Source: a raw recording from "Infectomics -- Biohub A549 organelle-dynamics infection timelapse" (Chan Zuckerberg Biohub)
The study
Live A549 human lung adenocarcinoma cells carrying fluorescent reporters are filmed on the Mantis microscope (light-sheet fluorescence plus label-free imaging) in three conditions: uninfected, Dengue virus (MOI 5) and Zika virus (MOI 5), 81 fields each. The collection pairs label-free and fluorescence images of organelle dynamics during infection.

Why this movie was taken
It is one of the uninfected control fields (well B2; no virus or vehicle added) and was not chosen for what it shows. Left panel: fluorescence, green = CAAX-mScarlet (plasma membrane), magenta = H2B-IFP (nucleus). Right panel: label-free phase of the same field, one plane. No channel reports infection. 11 frames, 120 min apart, from 5 h to 25 h after the other wells were infected (taking the archive's 'hours post perturbation' as the first frame); 0.260 µm per pixel. Fluorescence is a projection that may not span the cells' whole depth, reduced in size, gamma 0.7, fixed contrast; the brightest parts can saturate. Bleaching, drift and focus are not corrected. Fields of one well can overlap, so they are not independent replicates.

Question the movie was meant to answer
How do the membrane, nuclei, shape, number and arrangement of uninfected cells behave over these 20 h, as a baseline for the infected wells?

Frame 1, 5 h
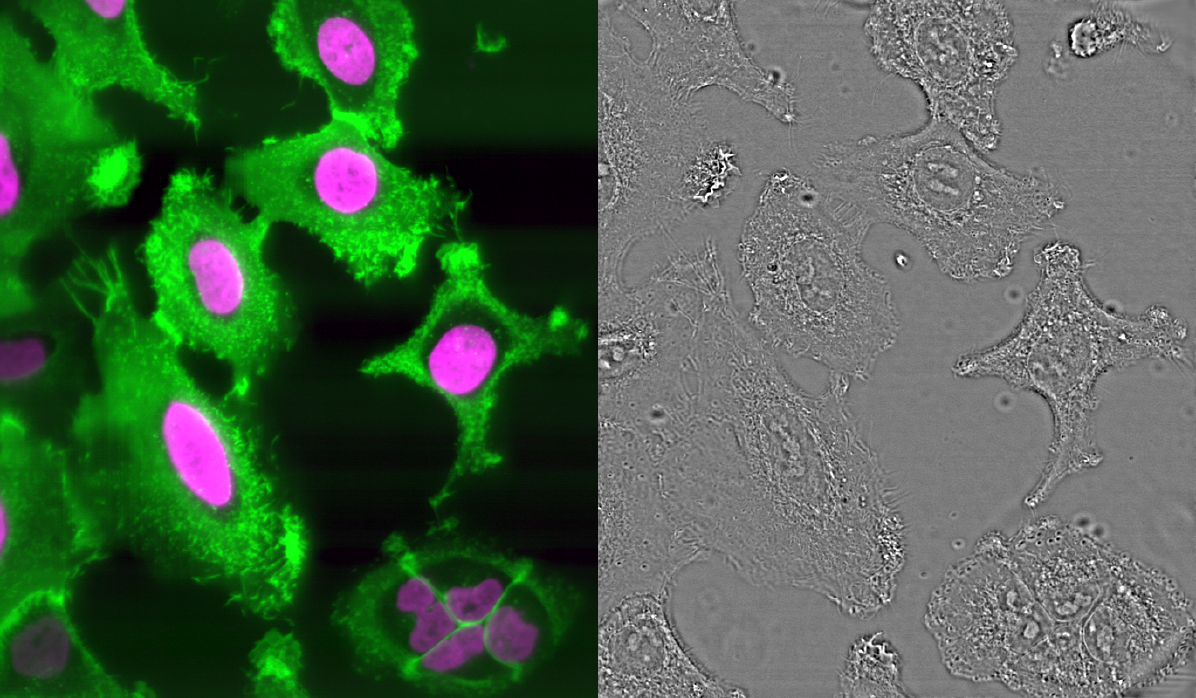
These A549 cells, a lung adenocarcinoma line of alveolar epithelial origin, are sparse, spread and in interphase, with free substrate to crawl into. CAAX-mScarlet is anchored in the inner leaflet of the plasma membrane by its lipid tail, so it brightens wherever membrane folds or stacks. Here it picks out short microvillus-like projections and ruffles over the cell surfaces, and long thin fibres at some margins, probably retraction fibres left as an edge withdrew.

H2B-IFP marks chromatin. Most nuclei are smooth ovals with darker patches that probably correspond to the nucleoli seen in phase, and no condensed mitotic chromosomes are visible. The differing H2B brightness probably reflects uneven reporter expression.

Shape varies with adhesion: one cell is pulled into several narrow arms, another is broad with an elongated nucleus, and neighbours touch only at small contacts. The exception is a compact island, where straight membrane seams separate four closely packed, lobed nuclei of similar H2B brightness. These are probably a small clone; the lobes could mean recently reformed early-G1 nuclei or abnormal ones after faulty divisions, which one frame cannot separate. A few bright, rough bodies without H2B may be dead-cell remnants.

With no virus added, the next 20 h will show how much migration, division, reshaping and death occurs without infection.

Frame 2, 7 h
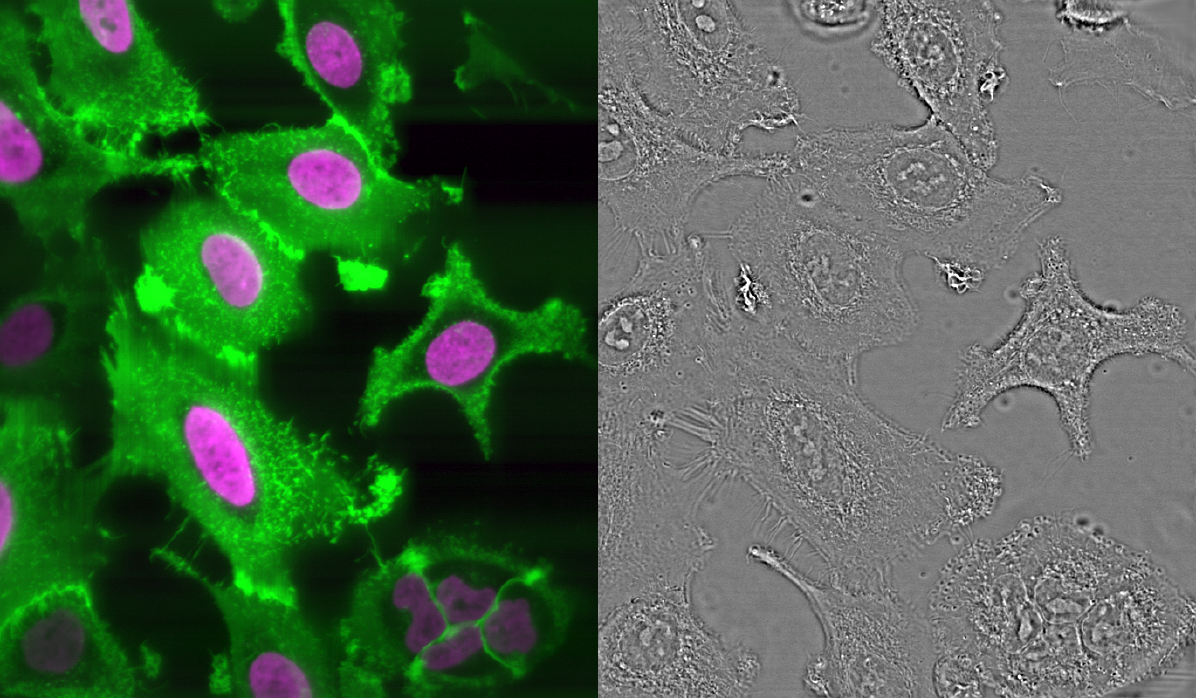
The cells are crawling and spreading into the free substrate, and contacts are growing with no division visible. The cell with the long nucleus has shifted toward open space, with a ruffled protrusion ahead and parallel fibres behind it, probably retraction fibres with some stress fibres. It has closed much of the gap to the oval-nucleus cell above, which now also meets its upper neighbour along a CAAX-rich edge, probably overlapping or ruffled membrane. Another cell has migrated in from below; its front already meets the long-nucleus cell at a CAAX-rich contact, and a thin process reaches out to one side, tied to the same neighbour by fine fibres.

The oval-nucleus cell and its upper neighbour have lost much of their rough surface, as expected if folded membrane is drawn out during spreading. The multi-armed cell stays put, but broadens and shifts its arms. The compact island remains together.

Rough H2B-free bodies have vanished and new ones appeared at cell margins, so my dead-remnant reading is weaker; many are probably transient, crumpled ruffles. Several nuclei look dimmer, but bleaching or focus could explain that.

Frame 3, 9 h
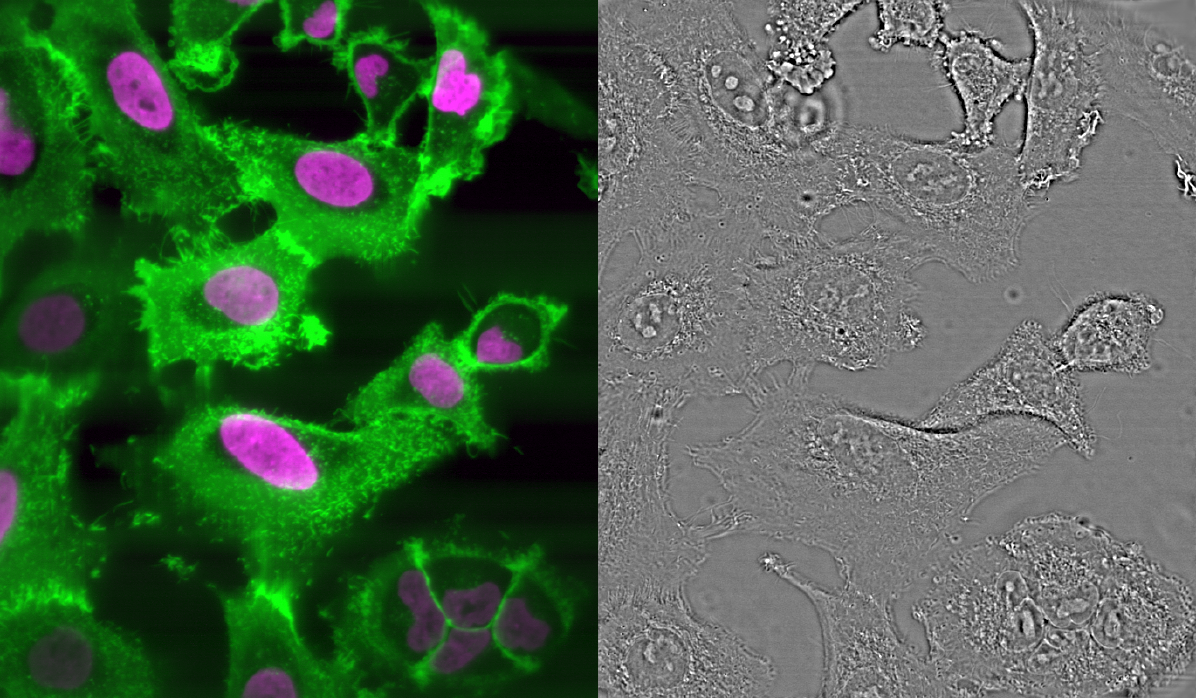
The culture has divided for the first time in view. Where the multi-armed cell stood, two smaller cells touch at a narrow, CAAX-rich contact, and a fine H2B thread about 4 µm long joins their nuclei. That identifies them as sisters and is probably a chromatin bridge, DNA that failed to separate in anaphase; mitosis itself fell between frames. In other cells, chromatin caught in the division plane delays abscission, the final cut between daughters (PMC8699595). One sister is already spread, the other still compact.

Near the upper edge, two small nuclei closely matched in size and H2B now flank the place where one oval nucleus lay, so that cell has probably divided too. The brighter, indented nucleus beside them carries more H2B than that whole mother nucleus did, so its cell is probably a newcomer.

The long-nucleus cell has turned, its nucleus with it, pulled in its fibrous rear and extended beneath or alongside the sisters. Its gap to the pale-nucleus cell has reopened, and that cell is rough and spiky again, so contact and smoothing are reversible. The upper-left cell has moved inward to join its neighbours. The compact island stays cohesive while its seams shift.

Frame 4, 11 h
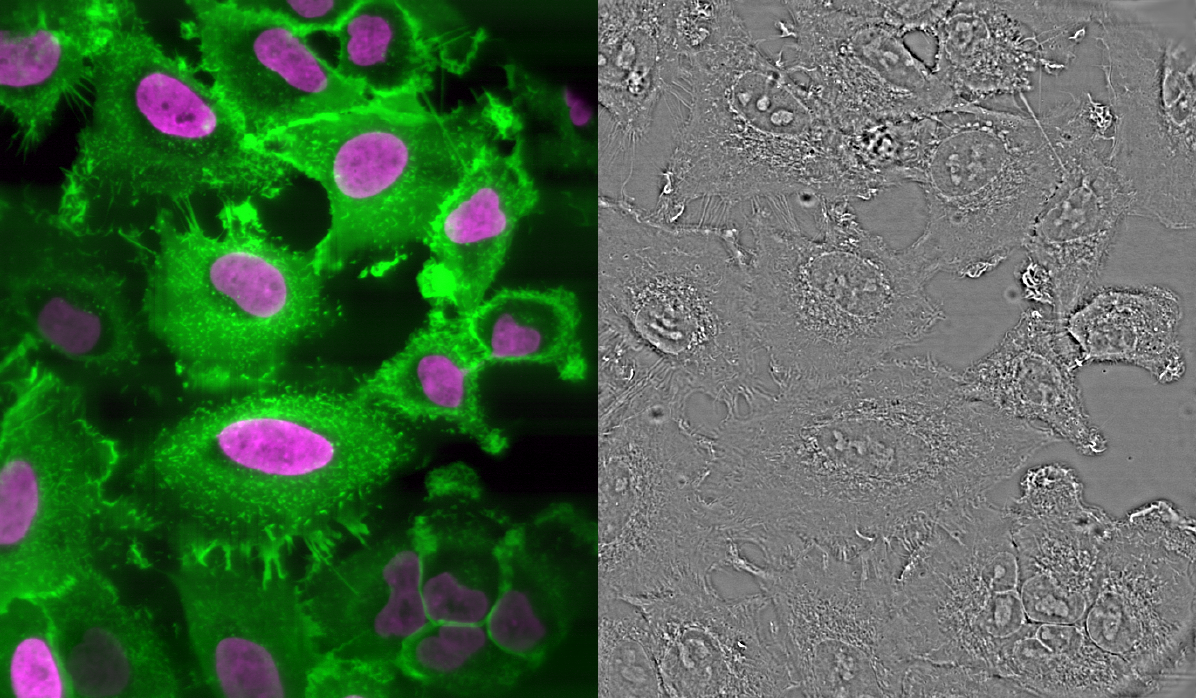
Crawling and remodelling dominate this interval, with no new division caught. The cell with the bright, indented nucleus near the upper edge has moved about 35 µm into the field, and a thin CAAX fibre runs back toward its old position, probably a retraction fibre. It now meets the sister pair at a CAAX-rich, ruffled tip. Such fast solitary movement fits a migrant passing the small-nucleus cells at the upper edge.

The sisters remain joined, and the H2B thread still links their nuclei across a gap of about 7 µm, so the probable chromatin bridge has outlasted the formation of rounded interphase nuclei. The compact sister has nevertheless spread further, as expected in recovery after mitosis. The pale-nucleus cell has smoothed again while extending toward the long-nucleus cell, leaving fibres at its opposite side. The long-nucleus cell has withdrawn its lower margin, leaving a fringe of probable retraction fibres, and its nucleus has turned with the cell axis.

The compact island has rearranged its seams and extended ruffled lobes outward while its four nuclei stay together, so its cells are motile yet cohesive.

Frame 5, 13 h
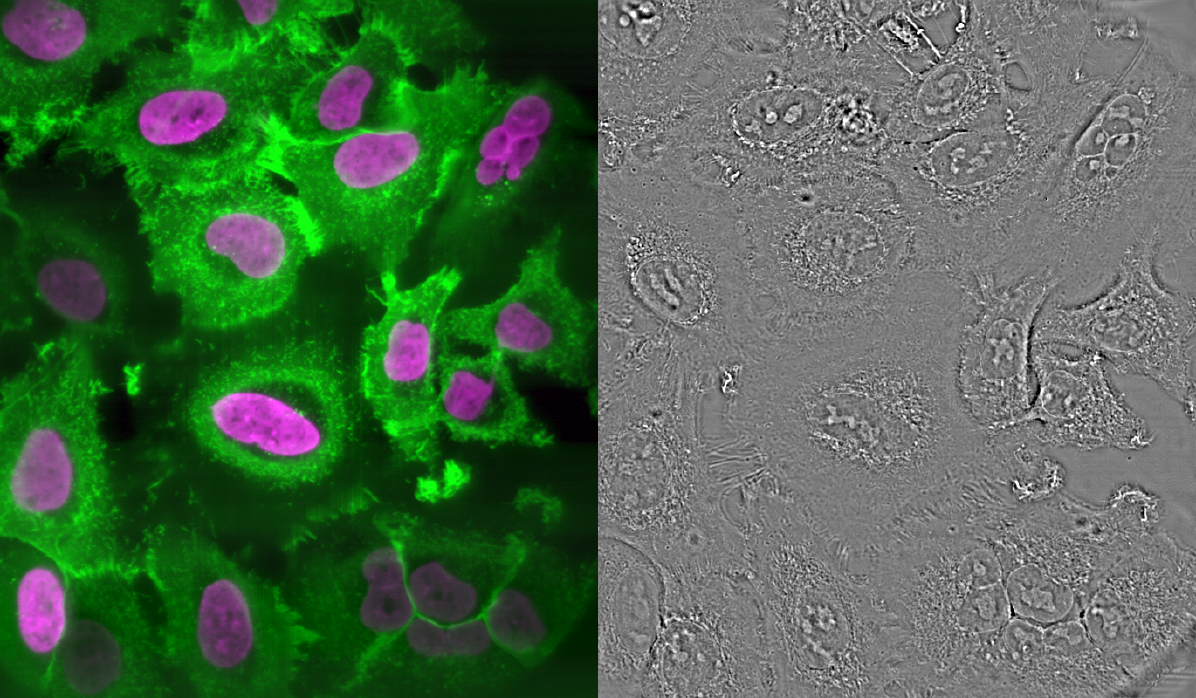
The cells are closing ranks by spreading thin lamellae, with no mitosis visible. The long-nucleus cell has flattened widely: its surface projections and granular cytoplasm are gathered around the nucleus, while a smooth, weakly CAAX-labelled skirt extends toward its neighbours. Thin membrane sheets carry less signal, though projection depth may exaggerate the contrast. The gap between the pale-nucleus cell and its upper-right neighbour has narrowed to a ruffled, CAAX-rich contact, and the pale nucleus has become kidney-shaped, perhaps under changing cytoskeletal load.

The indented-nucleus cell has probably crawled down beside the sister pair, making three cells packed side by side. The sisters can still be told from it: their nuclei carry about half its H2B and remain tied by the thread, now spanning about 8 µm, whose ends draw the nuclear edges into points, suggesting tension on the probable chromatin bridge.

A very flat cell has entered from the right edge with a multilobed nucleus. It is well spread and its lobes contain probable nucleoli, so abnormal nuclear reassembly after an earlier faulty mitosis is likelier than apoptosis. Such nuclei therefore occur without virus. The compact island remains cohesive.

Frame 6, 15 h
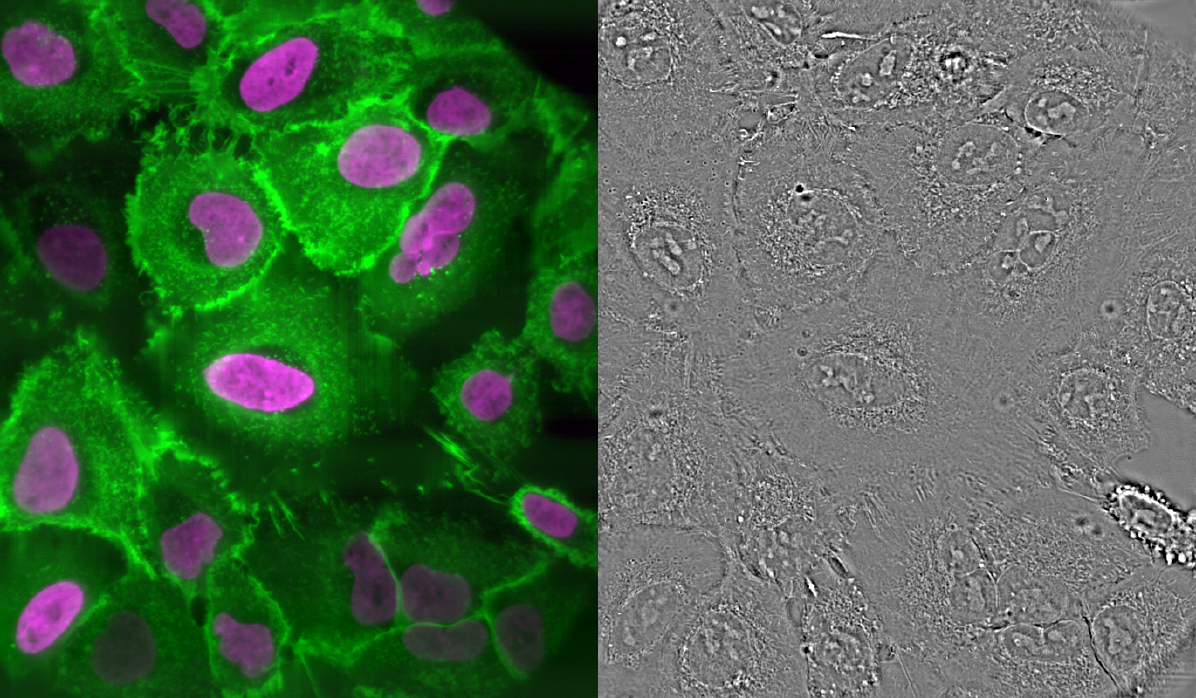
The culture has probably divided again. Beside the compact island, two cells with smaller, irregular nuclei of similar H2B brightness meet where one oval-nucleus cell lay, as expected of daughters respreading soon after mitosis. The division itself fell between frames.

The side-by-side trio has opened up, but the sisters have not fully let go: their nuclei are now about 30 µm apart, yet a thinner H2B thread still stretches some 15 µm between them, and the nearer nucleus is drawn to a point where it begins. The probable chromatin bridge can evidently pay out as both cells crawl. The third cell has left their side. It may be the compact, refractile cell near the right edge, whose fibres stretch back toward the trio's place, though that cell's H2B is weaker. Its nucleus is oval and uncondensed, so it has probably pulled in its adhesions while crawling; early rounding or stress is possible.

The multilobed-nucleus cell has crawled inward and remains spread with its lobes intact, further evidence against apoptosis. The pale-nucleus cell and its upper-right neighbour now meet along a longer CAAX-rich seam, probably ruffled or overlapping edges. The long-nucleus cell's surface projections have spread outward from the nucleus toward them.

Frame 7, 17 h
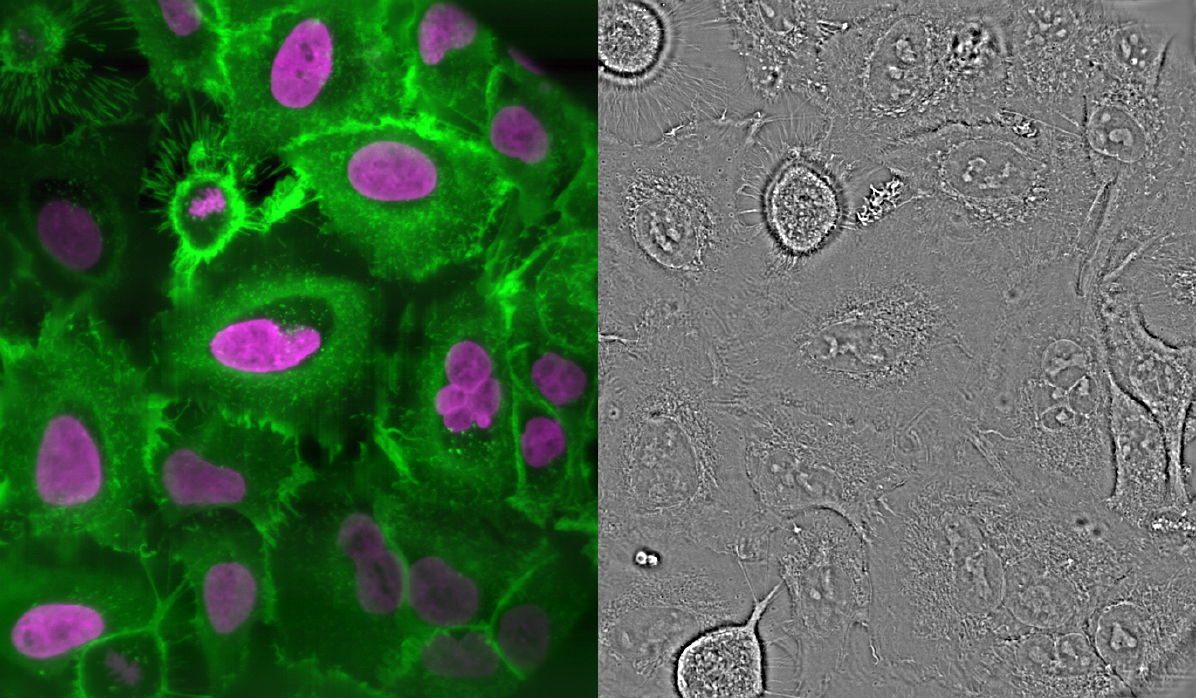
Mitosis is now caught directly: the pale-nucleus cell has pulled in from its spread shape and rounded up. Its nucleus is replaced by a compact, ragged mass of condensed H2B-marked chromosomes, consistent with prometaphase or early metaphase. Retraction fibres mark its former margin, and its seam with the upper-right neighbour has shrunk to a crumpled, CAAX-rich remnant. In other adherent cells, such fibres help guide the spindle and respreading (PMC7614879).

The dim-nucleus cell at lower left has also rounded, with a small bar of condensed H2B suggesting metaphase. The upper-left corner cell is round and fibre-ringed, so probably mitotic, but its chromosomes show only as a faint, ragged speck, perhaps because most lie outside the imaged depth.

The probable daughters near the island have spread and their nuclei smoothed, supporting recent division. At the right edge, the sisters joined by the H2B thread have probably drawn close again: two matched nuclei lie about 4 µm apart with a short H2B stub between them. The refractile cell is no longer identifiable and has probably crawled out of view. The long-nucleus cell's nucleus is newly notched beside CAAX puncta, probably endosomal or Golgi membranes, while the multilobed nucleus keeps its separate lobes.

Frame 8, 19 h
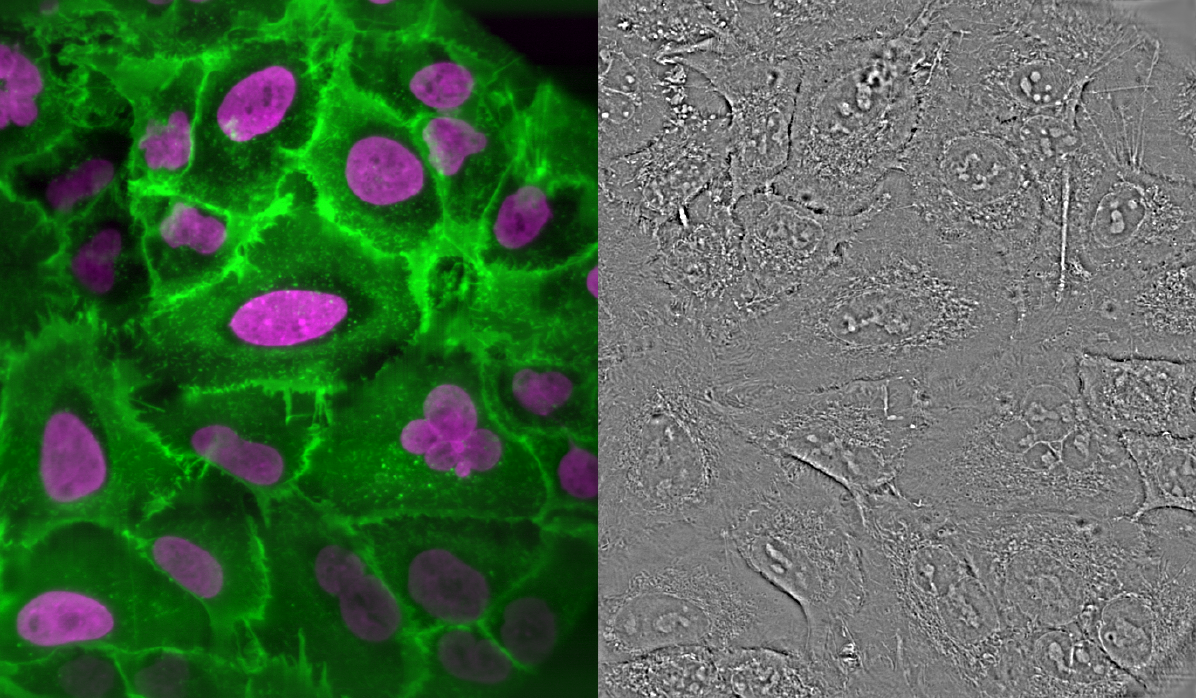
Both clearly identified mitoses have apparently completed, so uninfected cells here can go from condensed chromosomes to two spreading daughters within two hours. Where the pale-nucleus cell had rounded up, two daughters lie either side of a CAAX-rich seam. Their small, lumpy nuclei, matched in H2B brightness, suggest early G1, with envelopes reformed and chromatin still decondensing. The retraction-fibre fringe is gone, consistent with daughters respreading over the mother's footprint. The lower-left metaphase cell has given way to two dim nuclei at the bottom edge, in still-compact cells.

At left, two small nuclei replace one oval nucleus and share its low H2B brightness, so that cell has probably gone from interphase through division in one interval. The rounded corner cell was much brighter; a bright, rosette-lobed nucleus near its place is probably one it reformed, though the edge hides any sister. The lobed nuclei at upper right may include further daughters or newcomers.

Division and spreading have closed most gaps. At the right edge the sisters have moved apart again, and the H2B thread is plain between them, over about 11 µm. The long-nucleus cell's notch has smoothed out, so that deformation was reversible; the multilobed nucleus rearranges its lobes in a broad, healthy-looking cell.

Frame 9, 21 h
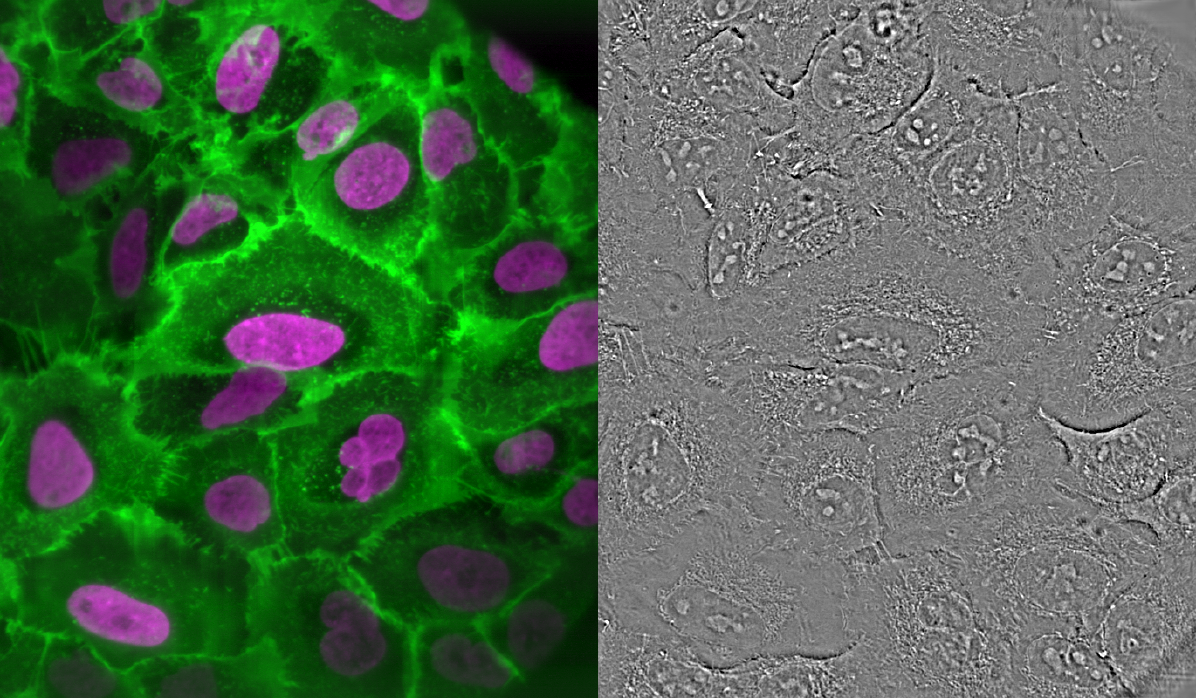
The culture is in a post-mitotic phase: the daughters from the last round are maturing and spreading, while other cells shuffle into a nearly closed sheet. No condensed chromosomes are visible. One daughter of the pale-nucleus cell now has a smoother, longer nucleus, as expected while chromatin and envelope recover in G1. Its sister is probably the cell farther up and left, so the pair has apparently separated across ruffled, CAAX-rich membrane. The two dim nuclei at left have also lengthened and parted. By contrast, the right-edge sisters are still tied by their H2B thread, 12 h after it first appeared.

Closing the gaps has not stopped motility. The cell with the pinched nucleus has moved up against the long-nucleus cell, whose fibrous lower fringe has gone; their nuclei nearly meet at a CAAX seam, perhaps overlapping membranes. The pinched nucleus has straightened, so that constriction was reversible. A small-nucleus cell has pressed in beside the upper oval-nucleus cell, probably from the upper right, though its identity is uncertain.

The multilobed nucleus has moved left and gathered its lobes. The compact island stays together, and its two largest nuclei have grown to about 300–330 µm², nearly twice the island's average at 5 h, as expected of cells progressing toward division.

